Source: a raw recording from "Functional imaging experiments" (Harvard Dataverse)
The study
Two-photon imaging of one mushroom body output neuron type per fly (MBON03, MBON04 or MBON22) in 27 tethered Drosophila on an air-supported ball, in five 5-minute trials. Housing and the introduction of a second fly vary between flies.

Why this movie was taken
One recording of many, not chosen for what it shows. It is epoch 1 of 5 (alone, 10 min after mounting), the control trial, from an adult female single-housed and never given a second fly (inferred from the label "iso-alone"). MBON22 (MBON-calyx) neurites express GCaMP6s and tdTomato. Three panels show one field: top, GCaMP6s (green, calcium); middle, GCaMP6s dF/F, black (0 or less) through purple and orange to pale yellow (1.5 or more), F0 being each pixel's 20th percentile, with dim pixels damped; bottom, tdTomato (magenta, calcium-insensitive). Single plane, 0.386 µm/pixel, orientation unknown; 300 frames 1.00 s apart, each the mean of 8 raw frames. No timed stimulus; walking is not shown. Rigidly aligned on tdTomato and smoothed, edges filled by reflection; focal drift, deformation and bleaching are uncorrected, so changes shared with tdTomato may not be calcium. The authors excluded the first minute because scan onset appeared to affect fluorescence.

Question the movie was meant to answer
Does calcium signal in MBON22 neurites change over five minutes in a fly that is alone, and if so where and when, relative to tdTomato?

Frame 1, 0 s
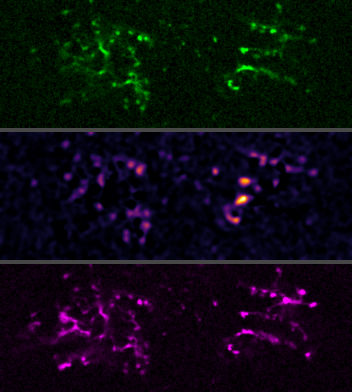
MBON22 is a mushroom body output neuron that collects signals in the calyx, where olfactory projection neurons contact Kenyon cells. In other work, most output neurons read Kenyon cell axons in the lobes, so this type is unusual in sampling activity near the circuit's input. Synaptic drive and voltage-gated channels would raise cytosolic calcium, which GCaMP6s reports with a lag of around a second, so individual spikes are not resolved here. The experiment asks how this calcium behaves over five minutes in a lone, unstimulated fly, giving a social-free baseline.

The plane cuts two separated groups of thin, beaded neurites, perhaps arbors in the two hemispheres, and the beads may be varicosities or branches crossing the plane. GCaMP6s is already uneven: it exceeds its later low-end baseline most strongly in a few neurites at the inner edge of one group, with weaker elevation in scattered beads of the other. Several branches bright in tdTomato show little GCaMP6s, so low calcium or unequal expression could both apply. The inner hot spots may mean locally raised calcium, but scan onset or a focal position that later shifts could also produce them; one frame cannot decide.

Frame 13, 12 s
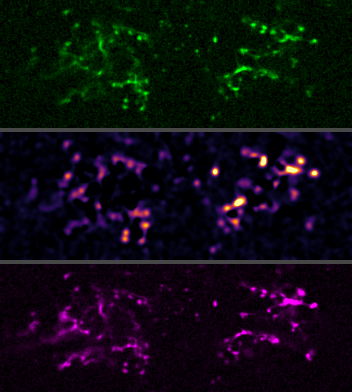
MBON22 neurites probably gain calcium late in this interval, most convincingly in the outer branches of the group that held the hot spots. Between about 8 and 12 s, GCaMP6s climbs steeply in a thick branch and its neighbouring beads there, although tdTomato was already bright in them at 0 s. Appearance of new tissue in the plane therefore cannot easily explain the whole rise. It also makes low calcium a better explanation than poor GCaMP6s expression for these branches' earlier dimness.

The other group brightens more weakly over the same seconds, which could reflect shared synaptic drive to the two arbors, but the fly's odour input and walking are unknown. Part of the change is motion: by 12 s tdTomato shows the inner loop replaced by separate beads and the long neurite differently sectioned, so new GCaMP6s spots there may be focal shift. This is also within the scan-onset minute, so spontaneous activity is not established.

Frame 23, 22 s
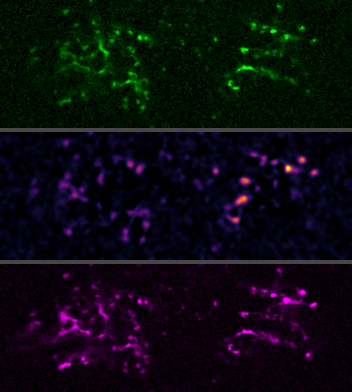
MBON22 calcium probably stays raised until about 19 s, then falls by 22 s in the outer branches of both arbors. The other group's outer branched neurite and the bead cluster below it reach their highest GCaMP6s at 14 to 18 s, and the beads around the thick outer branch hold theirs to 19 s. All then lose a fifth to a third of it by 22 s, while tdTomato in the bead cluster stays steady. Waning shared drive would fit, with pumps and exchangers clearing calcium and GCaMP6s unbinding limiting the visible decay.

The abrupt loss between 12 and 14 s is mostly displacement. The isolated bead between the groups loses about half its signal in both markers, the inner hook returns, the long neurite is sectioned differently and the thick outer branch looks slimmer. A bead just above the long neurite that gains GCaMP6s also gains tdTomato. Outer-branch elevation outlasts this shift, which strengthens the reading of the 8 to 12 s rise as calcium, although scan onset remains a possible trigger.

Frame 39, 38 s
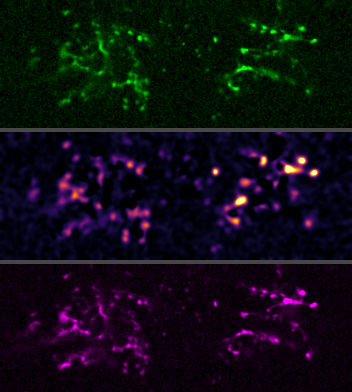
MBON22 calcium probably dips until about 28 s, then rises in the outer branches of both arbors, mostly by 34 s. GCaMP6s in the other group's bead cluster falls about a fifth from 22 to 28 s, then nearly doubles by 34 s. The outermost lower beads of the first group double over the same six seconds, and the beads around the thick outer branch rise too. tdTomato in the cluster and lower beads stays steady, so a plane change or scan-wide brightening explains the gain poorly. The slow decline seen at 22 s has not continued.

Calcium entry shared by the two arbors, perhaps through common calyx input or a change in the fly's state, would fit, but neither is measured.

The brighter step from 35 to 38 s is mostly motion. The isolated bead between the groups more than doubles in tdTomato and the thick outer branch gains over a third, while the other group's outer branches do not gain GCaMP6s. This is still the scan-onset minute, so the rise is not yet secure baseline activity.

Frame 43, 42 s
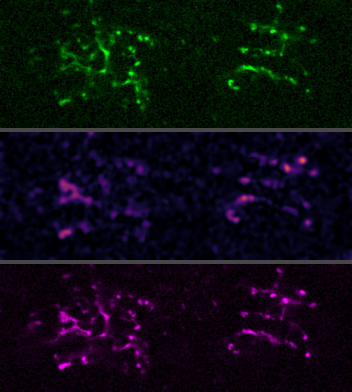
MBON22 calcium probably stays raised here in the other group while the plane through the arbors shifts back toward its usual depth. The sharp GCaMP6s fall between 41 and 42 s therefore cannot be read as calcium clearance. The isolated bead between the groups loses most of its tdTomato along with its GCaMP6s. The thick outer branch dims by nearly half in GCaMP6s and by almost as much in tdTomato, while a fine vertical neurite joins it. At 38 s hot spots sat beside below-baseline gaps, as displaced neurites would; by 42 s those gaps are gone.

The outer branched neurite of the other group and the bead cluster below it are the better controls. Their GCaMP6s is unchanged or slightly higher from 38 to 42 s, with tdTomato nearly steady, so raised calcium persists there. In the first group the outermost lower beads ease only slightly, so a small decline on that side may be mixed in. The hook and long neurite mostly follow their tdTomato.

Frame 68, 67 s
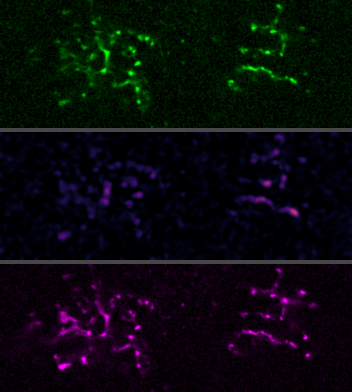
MBON22 calcium probably dips, recovers and then declines in the outer branches of both arbors. The other group's bead cluster loses about a quarter of its GCaMP6s by 46 s, regains it by 48 s and stays raised to 56 s. The outermost lower beads and the beads around the thick outer branch of the first group follow the same course. Between 56 and 59 s the cluster drops by 40% and the lower beads by more than half, although tdTomato in both stays steady to 67 s. A plane change explains this poorly, and the step is too abrupt for bleaching. Reduced shared drive, with calcium pumped out, would fit, as would a settling scan-onset effect.

The inner structures behave differently, because they report plane position. The hook, the inner long neurite and the isolated bead between the groups strengthen at 46 s in tdTomato as well as GCaMP6s. By 67 s the hook has faded in both and the long neurite's outer end has gained in both, as another focal shift would give. Overall elevation is now low, just past the excluded first minute.

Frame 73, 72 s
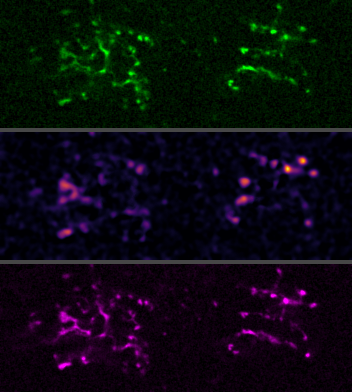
MBON22 calcium probably rises again in the outer branches of both arbors, partly reversing the decline noted at 67 s. The other group's outer branched neurite and the bead cluster below it gain GCaMP6s in steps from 68 to 72 s. The thick outer branch and its neighbouring beads brighten by 69 s, hold or ease slightly, then brighten further at 72 s. Most of these structures were already bright in tdTomato at 67 s, so new tissue entering the plane cannot easily explain the whole gain. Renewed shared drive would fit, though its source is unmeasured. The rise comes after the excluded minute, so a one-way scan-onset settling does not account for it.

Motion still contributes. The long neurite's outer end loses its GCaMP6s elevation within a second as the inner end and hook gain, supporting the focal shift suspected at 67 s. The isolated bead between the groups reappears in tdTomato at 69 and 72 s, when elevation is strongest, so those peaks are probably exaggerated.

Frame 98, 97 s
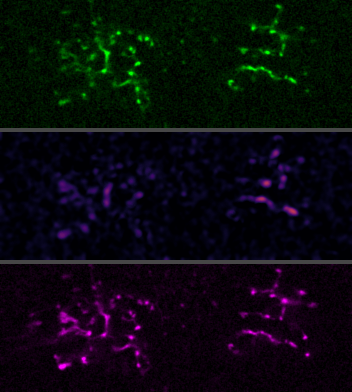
MBON22 calcium probably falls in both arbors between 76 and 80 s, recovers almost fully by 91 s, then falls again by 97 s. The elevation seen at 72 s holds or strengthens slightly to 76 s. By 80 s GCaMP6s has dropped about 40% in the other group's bead cluster and by half in the outermost lower beads of the first group. tdTomato in these beads changes little, and the isolated bead between the groups stays in plane, so this is good evidence for calcium clearance after shared drive wanes. It also suggests I gave motion too much weight in the 72 s peaks. After a small rise and dip around 82 to 85 s, both sets of beads regain their 76 s level by 91 s.

They then lose about a quarter and 40% of it by 97 s, again with fairly steady tdTomato, so the second decline is probably real as well. The inner redistribution is focal shift: by 97 s the long neurite's outer end, a bead on the neurite above it and the fine vertical neurite strengthen in both markers as the hook fades in both.

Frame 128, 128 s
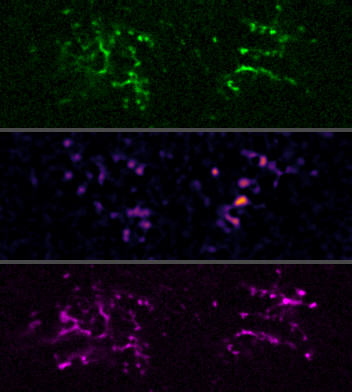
MBON22 calcium probably keeps falling in the outer branches of both arbors until about 121 s and then stays low. GCaMP6s in the other group's bead cluster drops by a quarter between 97 and 102 s and continues down to less than half its 97 s level by 128 s. The outermost lower beads of the first group fall by about 40%. The cluster's tdTomato dims only slightly, so sustained weaker drive fits better than focal shift or bleaching. This extends the decline seen at 97 s.

The inner structures brighten around 107 s, in the long neurite's outer end, nearby beads and the other group's inner vertical branch, and are weak again by 112 s. Their tdTomato rises and falls in the same proportion, so displacement explains this and no local calcium transient is needed.

The change between 123 and 128 s is also mostly focal shift: in tdTomato the isolated bead between the groups reappears, the thick outer branch strengthens and the fine vertical neurite fades. That thick branch gains little GCaMP6s despite its strong tdTomato, arguing against arbor-wide calcium entry.

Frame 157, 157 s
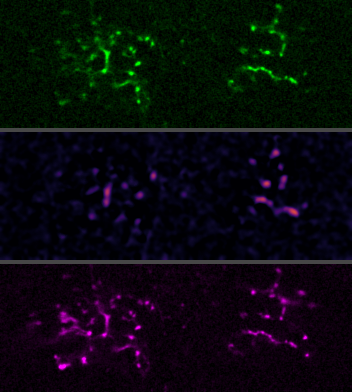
MBON22 calcium probably rises strongly in the outer branches of both arbors from about 131 s, peaks near 142 s and falls by 152 s. GCaMP6s in the other group's bead cluster climbs about threefold from its 128 to 130 s level and its outer branched neurite about doubles, with half the climb over by 134 s. The outermost lower beads of the first group and the beads around the thick outer branch rise with them. Their tdTomato was already strong at 128 s and changes little in the cluster and lower beads. Renewed shared drive would fit, and the recovery argues against bleaching as the main cause of the earlier low signal, which was not a lasting decline. The fall from 147 to 152 s is as broad, as if drive waned in both arbors together.

Motion still mixes in: the hook, the inner end of the long neurite and the isolated bead between the groups strengthen and weaken in both markers over the same seconds, so the apparent size in the thick branch is uncertain.

The pattern at 157 s is mostly focal shift. Signal moves to the long neurite's outer end, the fine vertical neurite and the other group's inner vertical branch, while tdTomato strengthens in the fine neurite, dims in the thick branch and loses the isolated bead.

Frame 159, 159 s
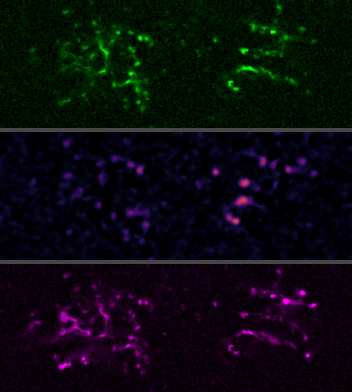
MBON22 probably shows little change in overall calcium here: the plane slides back through its arbors, reversing the shift noted at 157 s. GCaMP6s elevation leaves the long neurite's outer end, the fine vertical neurite and the other group's inner vertical branch. It appears in the hook, the long neurite's inner end, the bead above it and the isolated bead between the groups. Both sets are weak at 158 s, as an intermediate plane would give, and tdTomato makes the same exchange: the hook and isolated bead strengthen while the fine neurite fades.

The other group's outer branched neurite is the better control. Its tdTomato is nearly steady and its GCaMP6s rises only faintly, arguing against strong shared drive. The thick outer branch gains a little GCaMP6s, but its tdTomato nearly doubles. The hook about doubles in both markers, so its brightening needs no local calcium entry.

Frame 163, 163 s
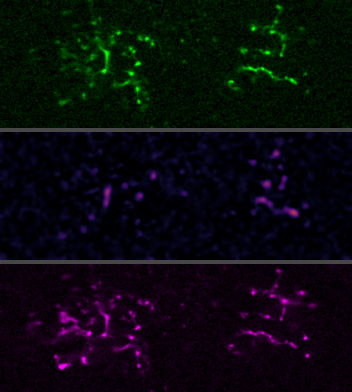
MBON22 calcium probably stays low and almost unchanged here, while the visible change is the plane alternating between depths of its arbors. The hook and isolated bead lose GCaMP6s by 160 s, partly return at 162 s and fade again at 163 s. The long neurite's outer end, the fine vertical neurite and the other group's inner vertical branch do the opposite. tdTomato makes the same exchanges, and calcium entry and clearance would not reverse so precisely between separate structures. Movement of the brain, perhaps with walking or muscle contraction, could cause this, but behaviour is not shown.

The hook, the long neurite's inner end and the bead above it are weaker in GCaMP6s at 162 than at 159 s, but in the hook tdTomato falls almost as much, so the plane has not fully returned and no local calcium fall is needed. The other group's outer branched neurite and the bead cluster below it stay near baseline; the cluster's GCaMP6s is very slightly higher by 163 s, too little to show renewed shared drive.

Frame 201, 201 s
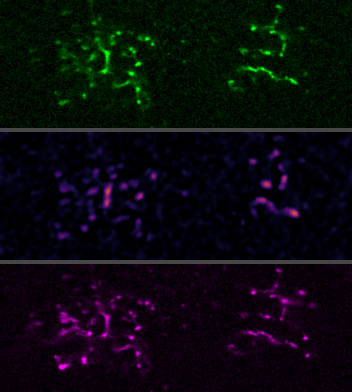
MBON22 calcium probably falls further to about 183 s, then rises in the outer branches of both arbors, peaking near 193 s, and falls by 201 s. GCaMP6s in the other group's bead cluster drops by over a third from 163 to 183 s, when visible elevation is mostly confined to plane-sensitive structures such as the inner vertical branch and the long neurite's outer end. It recovers from 186 s, jumps between 188 and 190 s and by 193 s is nearly three times its 183 s level. The outermost lower beads of the first group more than double, and the beads around the thick outer branch rise with them. tdTomato in the cluster and lower beads stays steady, so calcium entry, perhaps from shared drive, explains this better than focal shift or bleaching.

Between 196 and 201 s the cluster loses about 30% and the lower beads about half of their GCaMP6s, so the bout is ending. The inner vertical branch and the long neurite's outer end brighten then in tdTomato too, as in earlier plane shifts. The inner branches are slightly higher relative to tdTomato than at 163 s, but that difference is too small to count as remaining calcium elevation.

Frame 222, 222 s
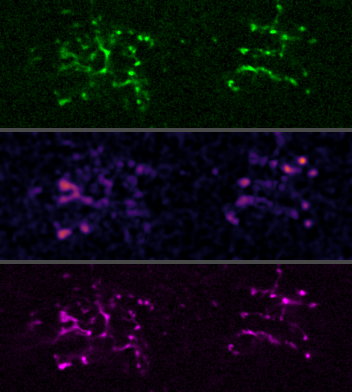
MBON22 probably regains calcium in the outer branches of both arbors and keeps it raised, most clearly in the other group. Its outer branched neurite and the bead cluster below it gain GCaMP6s from 201 to 208 s, stay elevated through 211 s, ease slightly by 219 s and strengthen again at 222 s, while their tdTomato stays bright and changes little. The beads around the thick outer branch also rise, though less steadily. Renewed or sustained shared drive would fit, and a gain this late argues against bleaching as the dominant trend.

The inner structures mostly report plane position again: the inner vertical branch and the long neurite's outer end weaken by 208 s, return by 219 s and fade at 222 s as the hook strengthens in both markers. This provides a useful comparison: at 219 s the plane resembles that at 201 s, yet the outer branched neurite and its bead cluster are clearly higher. Focal shift therefore explains their gain poorly, although it may exaggerate the final step, especially in the thick branch.

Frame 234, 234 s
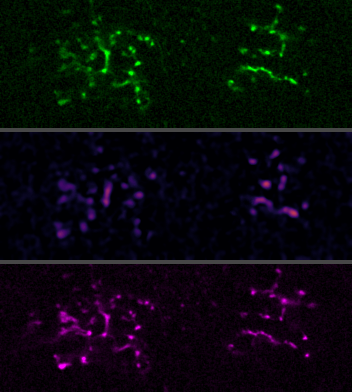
MBON22 calcium probably falls, rebounds briefly and falls again in the outer branches of both arbors, so the raised state noted at 222 s does not last. GCaMP6s in the other group's bead cluster drops by about a third to 227 s, then climbs to above its 222 s level by 229 s. The outermost lower beads of the first group rebound with it. Both then lose about 30 to 40% by 231 s and stay near that lower level to 234 s, with tdTomato almost steady. A short lapse and return of shared drive, followed by weaker drive with calcium pumped out, would fit.

The plane still alternates. By 228 s the hook gives way to the long neurite's outer end, the fine vertical neurite and the inner vertical branch; the hook partly returns at 232 s and fades again at 234 s. The planes at 228 and 234 s match closely, and the cluster and lower beads are lower at 234 s, which supports a real decline. The thick outer branch also dims, but its tdTomato falls by a similar fraction, and the hook follows its tdTomato, so neither adds evidence. The hot spots remaining at 234 s report plane position, not local calcium entry.

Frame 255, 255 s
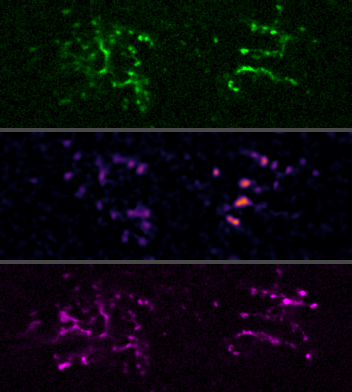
MBON22 calcium probably keeps falling in the outer branches of both arbors, extending the decline at 234 s. GCaMP6s in the other group's bead cluster eases to 237 s, recovers slightly at 240 to 243 s, then falls to about half its 234 s level by 254 s. Its tdTomato stays bright and steady. The outermost lower beads of the first group fall by more than half, partly with dimmer tdTomato. At 254 to 255 s the thick outer branch shows little elevation even as its tdTomato doubles, so arbor-wide drive appears weak.

The inner structures instead brighten by 241 to 245 s, dip at 248 s and peak at 251 s, in the inner vertical branch, long neurite, a bead above it and fine vertical neurite. The hook and isolated bead do the opposite in tdTomato, strengthening at the dip and fading at the peaks. In the inner vertical branch and the long neurite's outer end GCaMP6s hardly changes relative to tdTomato. Displacement to a further plane therefore explains these peaks, with little need for calcium confined to those branches.

The step to 255 s is another plane shift: the hook and isolated bead return in both markers as the fine vertical neurite and the long neurite's outer end weaken.

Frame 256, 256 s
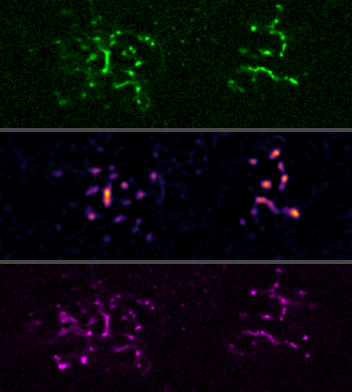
MBON22 probably undergoes little overall calcium change in this second. The plane slips back through its arbors, reversing the shift seen at 255 s. The hook opens into a faint loop and the isolated bead between the groups vanishes in both GCaMP6s and tdTomato, while the fine vertical neurite appears in both and the other group's inner vertical branch sharpens into a straight rod. GCaMP6s elevation moves to these structures and the long neurite's outer end. Calcium entry cannot add or remove tdTomato-labelled branches, so tissue displacement, perhaps from brain movement, explains the exchange best.

The bead cluster below the other group's outer branched neurite is the best control, because its tdTomato hardly changes, and its GCaMP6s stays low. The outer branched neurite dims somewhat in tdTomato and the thick outer branch by more than half, so they are weaker controls, but strong shared drive looks unlikely. The inner structures return with almost the same GCaMP6s relative to tdTomato as before, which fits displacement as the cause of their 251 s peak too.

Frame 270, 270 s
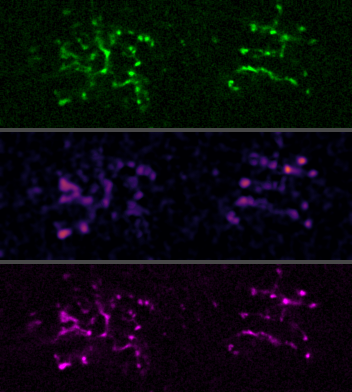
MBON22 calcium probably rises in the outer branches of both arbors, ending the low state noted from 251 to 256 s. The other group's outer branched neurite and the bead cluster below it have almost no GCaMP6s elevation at 258 s. They gain it by 261 s, strengthen at 263 s, ease at 265 s and recover by 267 to 270 s; the cluster more than doubles. Its tdTomato is already bright at 258 s and changes little afterward, so calcium entry explains the rise better than focal shift. The outermost lower beads of the first group follow the same course and gain at least as much in proportion, also with steady tdTomato. Renewed shared drive would fit, though its source is unmeasured. This late recovery again argues against bleaching as the dominant trend.

The early loss from the inner vertical branch and the long neurite's outer end mostly reflects the plane leaving its 256 s position. By 270 s the hook and isolated bead have strengthened in tdTomato too, so the final gain around the hook and thick outer branch is probably exaggerated by motion.

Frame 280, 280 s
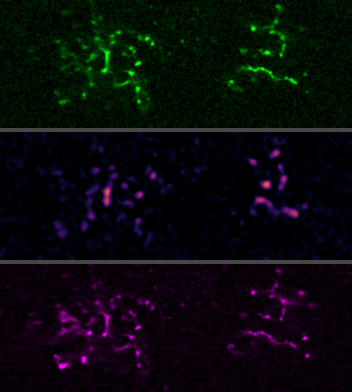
MBON22 calcium probably declines gradually in the outer branches of both arbors, so the rise noted by 270 s is not sustained. The bead cluster below the other group's outer branched neurite holds its GCaMP6s to 274 s, loses only about a tenth by 275 s and about a third of its 270 s level by 280 s. The outermost lower beads of the first group fall over the same seconds by nearly 40%. The cluster's tdTomato stays steady, so waning synaptic drive followed by calcium clearance would fit. The outer branched neurite loses GCaMP6s faster, but it dims in tdTomato too, so its loss is exaggerated.

The abrupt exchange between 273 and 275 s is mostly another plane shift. The hook, isolated bead and thick outer branch weaken in both markers as the fine vertical neurite emerges in both, while GCaMP6s elevation moves to the inner vertical branch and the long neurite's outer end. This plane then holds to 280 s with only small fluctuations, so those hot spots do not by themselves show new calcium entry.

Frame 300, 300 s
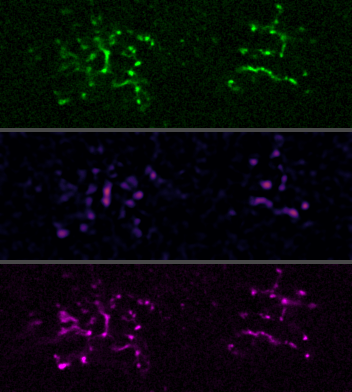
MBON22 calcium probably falls to a low in the outer branches of both arbors by 297 s, then rises abruptly at the end. GCaMP6s in the other group's bead cluster halves from 280 to 297 s and then doubles by 299 s. The outermost lower beads of the first group fall by more than half and then triple over the same two seconds. tdTomato in the cluster stays steady and in the lower beads changes far less than GCaMP6s. This looks like the start of another shared rise, although the movie ends before it can be followed.

The inner branches appear to fluctuate instead: the inner vertical branch, the long neurite's outer end and the first group's upper beads brighten to 287 s, dim by 290 s, rebound at 293 s and ease to 300 s. In the long neurite's outer end tdTomato follows the same course in nearly the same proportion. At 290 s the hook strengthens in both markers as the outer end fades. Displacement therefore explains these changes without a lapse in drive. The outer branches have waxed and waned rather than followed a steady five-minute trend, so this lone-fly baseline is probably not constant.

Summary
MBON22, one cell per hemisphere, extends dendrites in the mushroom body calyx, the pedunculus and the ventral lateral horn (PMC4273437). Synaptic drive should admit calcium and pumps clear it, a cycle GCaMP6s reports slowly. Here calcium probably waxes and wanes in bouts in the outer branches of both arbors. After early bouts at about 10 to 19, 29 to 42 and 47 to 56 s, in or near the scan-onset minute, it is high at 70 to 77, 88 to 95, 134 to 149, 189 to 198, 205 to 226 and 261 to 275 s, with a brief rebound at 228 to 230 s and a new rise at 299 s. It is lowest at about 120 to 130, 180 to 185, 250 to 256 and 290 to 297 s. High and low states differ about threefold, while tdTomato in the outermost beads stays nearly steady.

Inner branches show no such bouts. Their GCaMP6s follows tdTomato closely because the plane drifts through the tissue over five minutes, with repeated excursions of one or two seconds. The hook and isolated bead mark one side of this movement, and the inner vertical branch and long neurite's outer end the other.

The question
Yes, in the outer branches; unresolved in the inner ones. After the first minute the two arbors' outer branches rise and fall together, with a correlation of about 0.9 and no lag longer than a second. tdTomato does not predict most of this in the outermost beads, and similar planes can differ nearly threefold (183 and 193 s). There is no steady trend. In the inner branches tdTomato accounts for over 90% of the GCaMP6s variation, so their hot spots, including those at 0 s, are mainly plane position. Their GCaMP6s also creeps up relative to tdTomato; tdTomato bleaching, drift and slowly rising calcium cannot be separated. The first rise, near 10 s, may be a response to scan onset: early rises also occur in two later recordings of this fly. One fly without walking data cannot identify a cause.

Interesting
First, the outer branches of both arbors act as one. The same pattern recurs in the two later recordings (correlations 0.94 and 0.91), so confidence in the synchrony is high. It could mean common input, coupling between the two sides or the fly's state; brain-wide activity rises with walking in other work (PMC10168698). Imaging with walking recorded, with and without silencing projection neurons, would test it.

Second, the fluctuating outer branches have much less GCaMP6s relative to tdTomato than the quiet inner branches, in all three recordings. They could have lower resting calcium, belong to another compartment of MBON22, or belong to a different labelled cell. The mismatch is clear, its cause unknown. Single-cell labelling, antibody staining for both reporters and calcium-saturated imaging would separate these.

Third, outer-branch calcium tends to be high when the brain is still and low when it shifts (correlation about -0.5 here and in one later recording, weak in the other). These neurites may be more active at rest, or some motion artefact may remain; confidence is low to moderate. Synchronised video of legs, proboscis and abdomen, plus fast volumetric imaging, would test this.

